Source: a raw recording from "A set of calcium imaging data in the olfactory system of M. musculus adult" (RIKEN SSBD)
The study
In vivo two-photon GCaMP imaging of the adult mouse olfactory system (sensory neuron cell bodies, their axon terminals in glomeruli, and mitral/tufted cells), comparing activity during nasal airflow and during odors at several dilutions.

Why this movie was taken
It is one trial of a series pairing guaiacol or acetophenone with periodic or continuous airflow. Here: guaiacol 1:1000, periodic airflow, one artificial sniff per 0.6 s (both inferred). The cells are mitral/tufted, probably dendrites in glomeruli (inferred); GCaMP variant not recorded. Both panels show the same 509 x 24 µm strip, 0.66 µm per pixel. Top: fluorescence (gray). Bottom: dF/F against the mean of 47-52 s; black no change, red +30%, yellow +80%, white +150% or more, blue -25%, cyan -50%. 207 frames, 0.106 s apart, each the mean of 3 scans (about six frames per sniff), cover 47.0-68.8 s of a 76 s recording. Stimulus times are not recorded; odor onset at about 54 s is inferred from sampled trials of the series. The dF/F is blurred (4 µm); motion and bleaching are uncorrected, so drift can mimic signal. Nobody chose this trial for what it shows; it may be uneventful.

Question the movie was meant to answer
Does fluorescence along the strip change with periodic airflow or around the inferred odor time, and if so where, when and in which direction?

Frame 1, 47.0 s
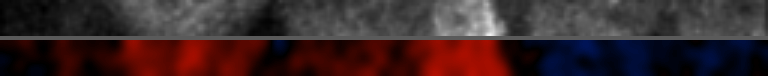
The strip probably crosses several glomeruli of the olfactory bulb, seen through GCaMP in the dendritic tufts of mitral and tufted cells. Each glomerulus collects axons from sensory neurons that express the same odorant receptor. These axons release glutamate onto the tufts, and calcium enters through NMDA receptors and voltage-gated channels, so GCaMP reports excitation together with the spikes that spread back into the tuft. Local interneurons can push the same signal down. From other work, many sensory neurons also respond to the mechanical force of airflow, so sniffing without odor can pace some glomeruli. This trial asks how that airflow rhythm, here probably one pulse per 0.6 s, combines with guaiacol.

The odor is not expected until about 54 s, yet the tufts are not uniform. The brightest patch, about 45 µm wide, sits roughly 20% above its own baseline mean and a broader one to its left about 15% above; the region between them is only weakly raised, and the tissue to the right is slightly below its mean. Different glomeruli may therefore be at different phases of an airflow-driven cycle, but one frame cannot separate that from spontaneous activity or slow drift; repetition at the sniff interval would.

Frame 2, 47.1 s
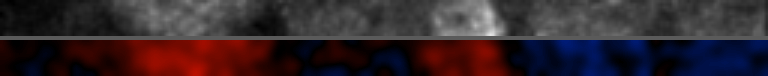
The tufts in the brightest patch are leaving a calcium peak: their dF/F falls from about 20% to 11% above the baseline mean. The tissue between the two raised patches falls back to about its mean, and the tissue to the right dips a little further below its own. The broad left patch stays raised at about 15%, so the decline is not shared equally.

If this is neural, excitation from the last airflow pulse is probably fading, with calcium being pumped out and GCaMP releasing it, while input to the left glomerulus lasts longer or arrives later. Local inhibition could add to the fall but is not needed to explain it. Averaged over the patch, the drop is several times the frame-to-frame noise of about 2% and within the decay rate of a fast GCaMP, though slight tissue motion could also produce it. A rebound within the next several frames would favor airflow pacing.

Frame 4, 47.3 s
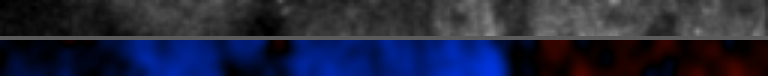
The tufts across the left and middle of the strip have swung from raised calcium to a trough, while those to the right have risen slightly. The middle region sinks first, already about 9% below its mean at 47.2 s and 12% below by 47.3 s. The brightest patch follows, from about 20% above its mean at 47.0 s to about 16% below it. The broad left patch falls last: it is still slightly raised at 47.2 s but about 11% low by 47.3 s. The right-hand tissue moves from about 6% below its mean to slightly above.

The fall seen at 47.1 s therefore looks like the start of a real decline. Airflow-driven excitation may be ending in one group of glomeruli as it begins in another. Because the baseline averages over many sniffs, dipping below it need not mean inhibition. The fall is brisk, but within reach of a fast GCaMP variant. Structures keep their lateral positions, arguing against a sideways shift, but movement in depth remains possible. Even a repeat at 0.6 s would not exclude motion locked to breathing or airflow.

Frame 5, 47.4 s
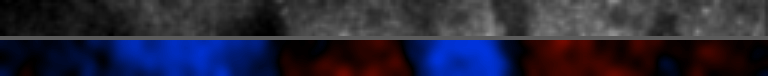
The tufts between the two low patches have probably been re-excited ahead of their neighbors. This roughly 85 µm wide territory, about the size of one glomerulus, jumps from about 12% below its mean to 4% above it in one frame. The brightest patch to its right sinks a little further, to about 19% low, and the broad left patch also deepens its trough, to about 15% low. The right-hand tissue is slightly more raised than before.

The middle territory therefore leads its neighbors in the rise as it did in the fall, and looks like a separate unit. A new volley of sensory input may reach one glomerulus earlier, or its tufts may respond sooner, while calcium elsewhere is still low. GCaMP can rise this quickly, more readily than it can fall. The sharp borders argue against a uniform brightness change across the strip, but movement in depth could still affect each structure differently, and this rise has not yet been seen to repeat.

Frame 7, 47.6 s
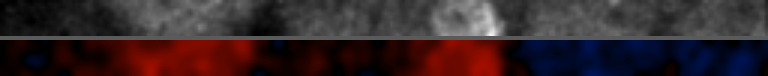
The glomeruli have been re-excited one after another, as expected if an airflow pulse paces them with different delays. The middle territory rises further at 47.5 s, to about 11% above its mean. The brightest patch joins it in the same frame, climbing from about 19% below its mean to 11% above and on to 16% at 47.6 s, and the broad left patch only nears its mean before reaching about 14% at 47.6 s. By then the middle tufts have largely subsided, while the right-hand tissue has slipped to about 4% below its mean.

The left patch has thus lagged the brightest one in both fall and rise, which suggests a real phase difference, perhaps from receptor sensitivity, the route of air through the nose or local circuitry. The pattern now resembles 47.0 s, about one inferred sniff earlier, providing the rebound that would favor pacing. The right-hand dip could reflect lateral inhibition or simply fading input. One cycle remains thin evidence, and airflow-locked movement in depth is still possible.

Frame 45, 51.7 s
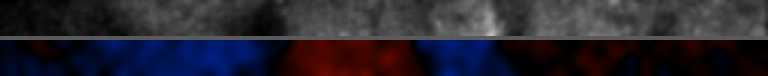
The tufts are still running the rhythm of 47 s, so over about four seconds before the expected odor the system has held a steady cycle with no clear change in strength. The order also holds: the middle territory is raised first, at 51.0 s, the brightest patch jumps from about 17% below its mean to 14% above by 51.1 s, and the left patch peaks last, near 51.3 s. By 51.7 s the middle tufts are up again while both neighbors are low, a repeat that fits the inferred sniff interval.

The period over this stretch is 0.60 s, which strengthens airflow pacing, probably through mechanosensitive sensory neurons, with a steady delay for each glomerulus. In rats, applied nasal airflow also gives mitral/tufted cells a respiration-like rhythm (PMC3027679). In this strip the rhythm is absent when airflow is continuous, so the pulses drive it. The brightest patch rises within a frame or two but takes about 0.3 s to fall, as expected for calcium entry followed by clearance. The right-hand tissue peaks as the left and brightest patches bottom out, which could mean earlier or later input, or inhibition. Movement locked to the pulses remains possible, though these differing delays make it a less simple explanation.

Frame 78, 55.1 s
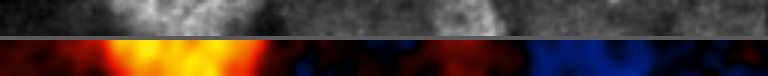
Guaiacol has probably reached the sensory neurons, and the tufts now fire a much larger burst than airflow alone produced. At 54.5 s they still show the ordinary rhythm. One frame later the middle glomerulus leaps from about 10% to nearly 80% above its mean, while the left one swings from about 13% below to 45% above, then peaks near 140% at 54.8 s. The far-left tissue reaches about 40%, as does the brightest patch, later. A rise this large, confined to sharp, stationary territories, is hard to explain by movement.

The odor seems to ride on the sniff cycle: the middle glomerulus still leads. It is back to its mean by 55.0 s, whereas the left stays about 70% up at 55.1 s, suggesting stronger or longer input there; local inhibition may shorten the middle response. The left now rises before the brightest patch, so its earlier lag was not a fixed delay. The tissue just right of the brightest patch sinks to about 10% low and stays there, roughly twice its pre-odor dips and no longer cycling, so it is perhaps laterally inhibited.

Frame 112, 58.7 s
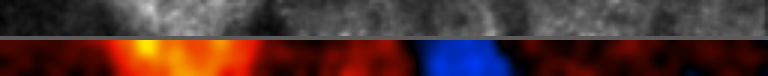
Guaiacol is now driving the glomeruli unequally. About four seconds after the inferred onset, the left tufts still swing with every sniff, from about 50% above their mean to 130% and back within 0.6 s, so their peak has nearly held since the first burst. Because their trough never reaches baseline, each sniff probably adds calcium before the last load is cleared, on top of lasting odor input. The far-left tissue follows more weakly. The middle glomerulus still peaks first but reaches only about 35%, half its first burst, and dips about 7% below its mean.

The narrow patch that was brightest before odor loses ground sniff by sniff: its peaks run from about 40% twice to 30, 20, 11, 8 and 4% above its mean, with troughs now near 20% below, and it peaks after the left tufts. Receptor adaptation or local inhibition, perhaps recruited by the strong left glomerulus, could explain this. A slow focus shift is less likely, since a second guaiacol trial of this strip repeats the loss and an acetophenone trial does not. The dip in the tissue just right of it fades by about 57.5 s, after which that tissue again cycles around its mean, high when the narrow patch is low.

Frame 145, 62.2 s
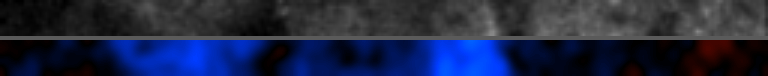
Guaiacol's drive has probably ended, leaving two of the territories it excited in a suppressed state. The left tufts fire their last burst near 60.1 s, miss the next one and sink through their mean by 60.9 s. Over a whole sniff they now stay about 12-20% below their pre-odor mean with barely a ripple; the far-left tissue is back near its mean. Airflow evidently continues, because the middle glomerulus still rises from about 4% below its mean to 20% above at 61.9 s and subsides by 62.1 s, a swing about as large as before odor on a slightly raised level.

The left baseline included airflow-driven calcium, so losing that drive alone could lower it. In other work, odor and airflow share the sensory neurons' cAMP cascade, so adaptation to guaiacol could blunt both; lingering inhibition or hyperpolarization of the tufts is another possibility. The narrow patch sits lower still, cycling between about 15% and 30% below, after a decline that began during odor. Uniform bleaching does not fit the middle and right-hand tissue, and focus drift is unlikely because a repeat guaiacol trial shows the same fall.

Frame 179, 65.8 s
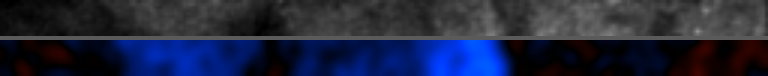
The left tufts are beginning to follow the airflow again, so their suppression after guaiacol is probably lifting. At 62.2 s they barely rippled; by about 63.8 s their swing had grown, and now they move within one sniff from about 20% below their pre-odor mean at 65.4 s to about 7% below by 65.6 s, then sink again. That is still less than half their pre-odor swing and never reaches baseline. Partial recovery over a few seconds fits sensory neurons regaining sensitivity after adaptation, or inhibition wearing off; the calcium signal cannot tell these apart.

The middle glomerulus keeps its rhythm, jumping from about 6% below its mean to 17% above and returning within about 0.3 s, and it still leads. The narrow patch rises after it, but only from about 32% to 14% below, so its airflow input persists on a lowered baseline. Lasting suppression could explain that better than focus drift, since the middle holds its level and a repeat guaiacol trial shows the same low baseline. The right-hand tissue still peaks as the left and narrow patches bottom out, roughly a quarter of a cycle ahead of the middle.

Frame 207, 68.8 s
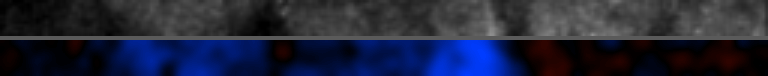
The glomeruli are returning to their airflow rhythm, with timing recovered ahead of baseline calcium. The pre-odor order holds in the last sniff: the middle glomerulus peaks first at 68.5 s, about 16% above its mean, the narrow patch at 68.6 s and the left tufts at about 68.7 s, though the narrow patch now trails the middle by about 0.13 s where it trailed by 0.10 s before odor. The narrow patch climbs from about 31% below its mean to within 5% of it, a larger swing than at 65.8 s. The left tufts still move only from about 18% to 6% below, so they have gained little since then.

The narrow patch's growing peaks suggest regained sensory drive or fading inhibition, and further weaken focus drift as an explanation. Its low troughs could reflect lasting hyperpolarization or faster calcium clearance. The right-hand tissue still swings weakly, high when the left and narrow tufts are low. Airflow pacing thus survives guaiacol, but the left glomerulus, which responded most strongly, has not fully recovered.

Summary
Sensory neurons sharing an odorant receptor converge on one glomerulus, where their glutamate release raises calcium in mitral/tufted dendrites, seen here with GCaMP. Before odor (47-54.5 s), the glomeruli probably followed each airflow pulse, cycling every 0.60 s with swings around their means of about 12% in the middle territory, 15% in the left and 20% in the narrow bright patch. The middle led, the narrow patch followed by about 0.10 s and the left by about 0.15 s, while the right-hand tissue cycled weakly, high when the left and narrow patches were low. From about 54.6 s, guaiacol probably added strong drive: the left glomerulus reached about 140% by 54.8 s and still cycled between about 50% and 130% at 58.7 s. The middle one peaked near 80%, then weakened to about 35%. The narrow patch peaked near 40% for two sniffs, then sank step by step below its mean. The last left burst peaked near 60.1 s, and the left tufts were below their mean by 60.9 s. Afterward the left tufts and narrow patch stayed low; their airflow rhythm partly recovered by 68.8 s, perhaps as adaptation or inhibition faded.

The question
Yes to both parts, but stimulus times are not recorded and motion is uncorrected. Periodic change is clear throughout, at the inferred sniff interval. In this strip it is absent under continuous airflow, so the pulses cause it, although that alone does not exclude pulse-locked movement. Around the inferred odor time, fluorescence rises steeply in the left, far-left and middle territories and the narrow patch (54.6-55.1 s), stays high on the left to about 60.5 s, then falls below the pre-odor mean in the left territory and narrow patch (62.2-68.8 s). The tissue just right of the narrow patch dips about 10% at odor onset and recovers by about 57.5 s. A second guaiacol trial repeats this sequence, and acetophenone gives a different pattern (the left and middle territories fall during most of the odor, while that right-hand tissue is strongly excited), so the burst is odor-specific. Its timing relative to the valve remains inferred.

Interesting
1. Glomeruli peak in a repeatable order under airflow, yet the left one overtakes the narrow patch in nearly every odor sniff, leading it by about 0.06 s on average where it had lagged by 0.03 s, and the repeat trial agrees. The old order returns after odor. Odor identity may thus be carried partly by latency, though a large, fast odor response could also simply peak earlier. Align many trials to a recorded valve signal and vary odor dilution.

2. The left glomerulus, the strongest responder, loses about two thirds of its airflow rhythm after odor, while the middle one keeps its own. Receptor adaptation or lasting inhibition could do this. The loss is clear and repeats; its cause is open. In other work, habituation after 30 s of odor was traced to the sensory neurons (PMC4585128), but this odor was shorter. Image sensory terminals and tufts together, then block GABA receptors locally: loss already present in terminal calcium would favor a presynaptic cause, such as adaptation or presynaptic inhibition.

3. The narrow patch sinks during guaiacol and stays low, in both trials but not with acetophenone, which makes focus drift unlikely. Relative to the tissue just right of it, this patch also rests about 40% dimmer in continuous-airflow trials, so its low level after odor may partly be lost airflow-driven calcium. Lateral inhibition is the alternative, and could also explain the dip in the right-hand tissue at odor onset, which occurs under continuous airflow too. Confidence in either cause is low. Add a calcium-insensitive red marker, and silence periglomerular interneurons.

